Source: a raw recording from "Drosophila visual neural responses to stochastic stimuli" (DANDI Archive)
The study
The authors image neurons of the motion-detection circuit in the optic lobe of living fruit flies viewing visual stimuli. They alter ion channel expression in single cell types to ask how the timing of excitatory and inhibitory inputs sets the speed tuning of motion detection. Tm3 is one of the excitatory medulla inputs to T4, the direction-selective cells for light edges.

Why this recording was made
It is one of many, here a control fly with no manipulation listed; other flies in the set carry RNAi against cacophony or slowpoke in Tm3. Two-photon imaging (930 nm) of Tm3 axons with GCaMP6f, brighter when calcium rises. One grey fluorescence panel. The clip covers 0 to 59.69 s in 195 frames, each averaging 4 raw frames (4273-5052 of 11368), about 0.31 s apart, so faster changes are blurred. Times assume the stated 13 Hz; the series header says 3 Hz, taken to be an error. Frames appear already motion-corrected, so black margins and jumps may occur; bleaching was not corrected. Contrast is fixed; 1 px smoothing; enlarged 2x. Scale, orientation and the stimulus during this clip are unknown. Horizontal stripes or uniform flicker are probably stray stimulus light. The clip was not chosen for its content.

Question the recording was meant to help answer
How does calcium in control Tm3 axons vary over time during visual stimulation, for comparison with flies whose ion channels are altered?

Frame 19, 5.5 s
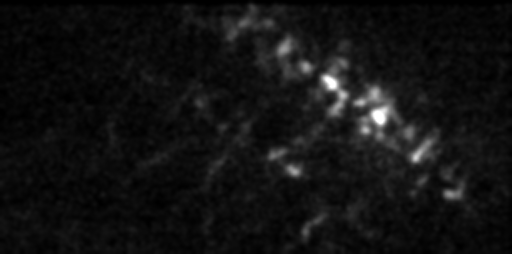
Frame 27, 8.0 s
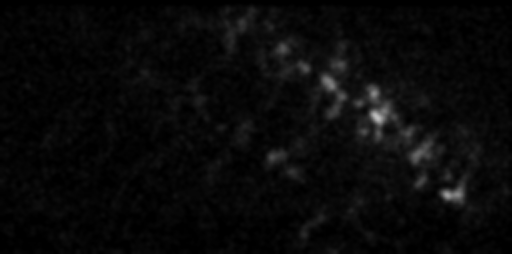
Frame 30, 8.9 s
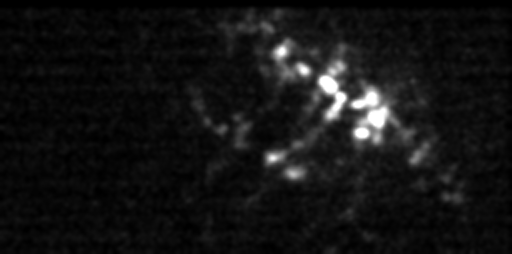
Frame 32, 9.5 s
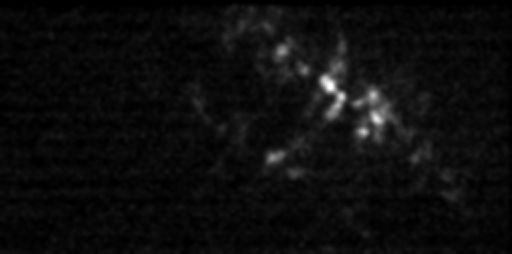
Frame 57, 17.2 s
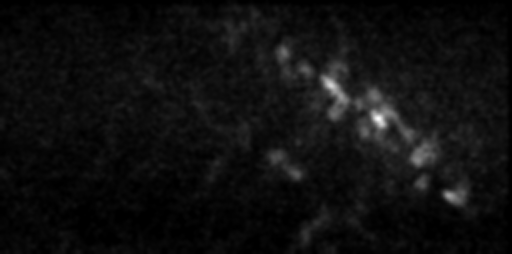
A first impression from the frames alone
The response pattern may repeat about every 30 s, three cycles apart, as if three fixed stimulus segments were replayed. The notes describe a 10 s alternation, but the details match better three cycles apart. A dark background followed by a center surge at stripe onset, with the end terminal failing, occurs at 8.0-8.9 s and again at 38.2-39.1 s, and these frames look strikingly alike. In the preceding active phases, center peaks at 5.5 and 7.4 s match those at 35.7 and 37.2 s. The next pair also lines up: 14.8 s peak with 44.6 s, 16.0 s dip with 45.8 s, 17.8 s dip with 47.4 s, 18.2 s peak with 48.0 s. In the third pair, 24.9 and 25.8 s match 54.5 and 56.0 s, but the 26.5 s dip has no clear match. Inference: the stimulus may contain repeated frozen segments, which would make this one clip a set of repeat trials and allow reliability and adaptation of Tm3 to be measured. Peaks are only about 1 s apart and were compared by eye, so chance matches are likely to contribute.

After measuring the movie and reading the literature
No 30-second replay; flies probably share one flicker sequence
One fly's responses looked as if three stimulus segments were replayed every 30 seconds, but the background light, a rough readout of the screen, does not repeat that way, while it does match two other flies filmed at an overlapping point of their sessions, so the flicker was probably one scripted sequence shared by those three recordings.

What could not be tested comes first: there is no stimulus log, no 13 Hz series, and the source paper would not open.

Tm3 axons of this control fly are active during about 5 s of flicker, alternating with about 5 s of a steady screen that leaves stripes in the picture. The first reader saw active phases alike three cycles apart and proposed that three frozen segments were replayed.

The likeness is real in the centre of the terminal row. It correlates 0.72 with itself 30 s later, and with the mean cycle removed whole tissue reaches 0.50 at exactly 30.0 s, more than at any other lag. The surge at 8.9 s does resemble 39.1 s. But there are only three pairs of phases, p cannot be better than 0.067, and removing slow trends gives p = 0.2. The end terminal shows no 30 s preference, and 5.5 s does not match 35.7 s in spatial pattern.

The background, which I infer is largely stray screen light, does not repeat: phase pairs give +0.38, -0.39, +0.38, and the best value near 30 s is 0.24, at the wrong lag. A simulated replay gave 0.53, 5th percentile 0.38. This is the first reader's own refutation test, applied to the averaged clip.

The same measurement does find a shared stimulus. Of five other movies, two overlap this clip in session time, and both match it in background: 0.62 for a control, one frame from the offset predicted by raw-frame numbers, and 0.57 for a cacophony-RNAi fly, at an offset found by search; nothing else exceeds 0.27. Both survive removing the tissue signal (0.39, 0.53). Between the controls, same-cycle phases average 0.61 and phases three cycles apart -0.04.

Several measurements go against a simple story. Tissue matches in only one of those two flies, narrowly (0.40 against 0.35). The two other flies barely match each other over their 44 common frames (background 0.31 against 0.30; tissue negative). Tissue three cycles apart is raised between controls, 0.37 against 0.11, but 0.44 against 0.43 when jitter is allowed.

I conclude that exact 30 s replay is very unlikely here, and that these three recordings probably share one scripted flicker sequence. Why the centre looks periodic is untested: chance among a few smooth envelopes is favoured, and three rotating stimulus classes remain possible. The nearest work opened uses 500 s noise sequences (PMC13211874). Nothing biologically new is left; the clip should not be treated as repeat trials.

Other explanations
1. Exact replay of three frozen segments. For: centre 0.72 and tissue 0.50 at 30 s. Against: background and end terminal, in this fly and between flies. About 4%.
2. Three stimulus classes in rotation, fresh noise each time. For: tissue preference in both controls; phases 2, 5 and -1 alike in tissue (0.47-0.74) and background (0.37-0.74). Against: classes 0 and 1 do not repeat in background (-0.46 to 0.68, mostly negative); pooled across five flies, multiples of three cycles are no better than others (tissue 0.22 versus 0.23; background 0.09 versus 0.06), though RNAi alignment is assumed. About 20%.
3. Motion, splicing, duplicated frames. Against: a check. About 1%.
4. Slow intrinsic or behavioural rhythm of about 30 s. For: present in tissue, not background. Against: only two periods seen, not the best lag in the other five. About 4%.
5. Cross-fly match is only the common 10 s gating. Against: survives removal of the mean cycle and is unique among offsets. About 2%.
6. Background is leaked tissue fluorescence, not screen light. For: background-tissue r 0.52 in main, 0.99 in rec_15982314. Against as a full account: the cross-fly match survives regressing out tissue (0.39, 0.53). Partly true; screen light as its source is inferred.

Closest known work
Nearest opened: PMC13211874 (keyword passages): fly optic-lobe calcium imaging (C2/C3, Mi1) with ternary white noise running 500 s. Same: long noise sequence for extracting filters. Differs: spatial bars, no 5 s on/off gating in passages seen, not Tm3, no 30 s repeat. PMC8371135 (keyword passages): Tm9/T5 imaging with ternary noise bars after 3 s of grey; no replay analysis in passages seen. PMC4425674 (keyword passages): deterministic m-sequences in hoverfly neurons, start positions repeated, at least 3 s mean luminance between trials. PMC9474608 (source): could not be opened. Left as new: nothing biological; only the practical point that these recordings can probably be aligned by session time.

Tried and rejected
Permutation of phase order: 15 distinct pairings, p cannot fall below 0.067. Pooling modulo three cycles: no effect, but depends on an assumed 190-frame start shift for RNAi flies. Tissue match with the cacophony-RNAi fly: none (0.11). Triangle closure between the two other flies: inconclusive, 44 frames. Per-pair jitter of about 1 s raises all correlations and shrinks the same / three-cycle difference (same cycle 0.61, three apart 0.36, others 0.30 in background). Pattern matching at 30 s: not specific. rec_15982192: slow transients, poorest fit to the gating (0.54), left out of pooled tests.
Could processing have made it? Averaging 4 raw frames smooths flicker into envelopes and so favours chance likeness in tissue; the excerpt gives only three pairs. A half-frame misalignment at 97.5 frames weakens fast background matches, but half-frame interpolation did not recover one, and a simulated replay survived the averaging. Motion correction and spatial smoothing would not produce a 30 s lag (inference).

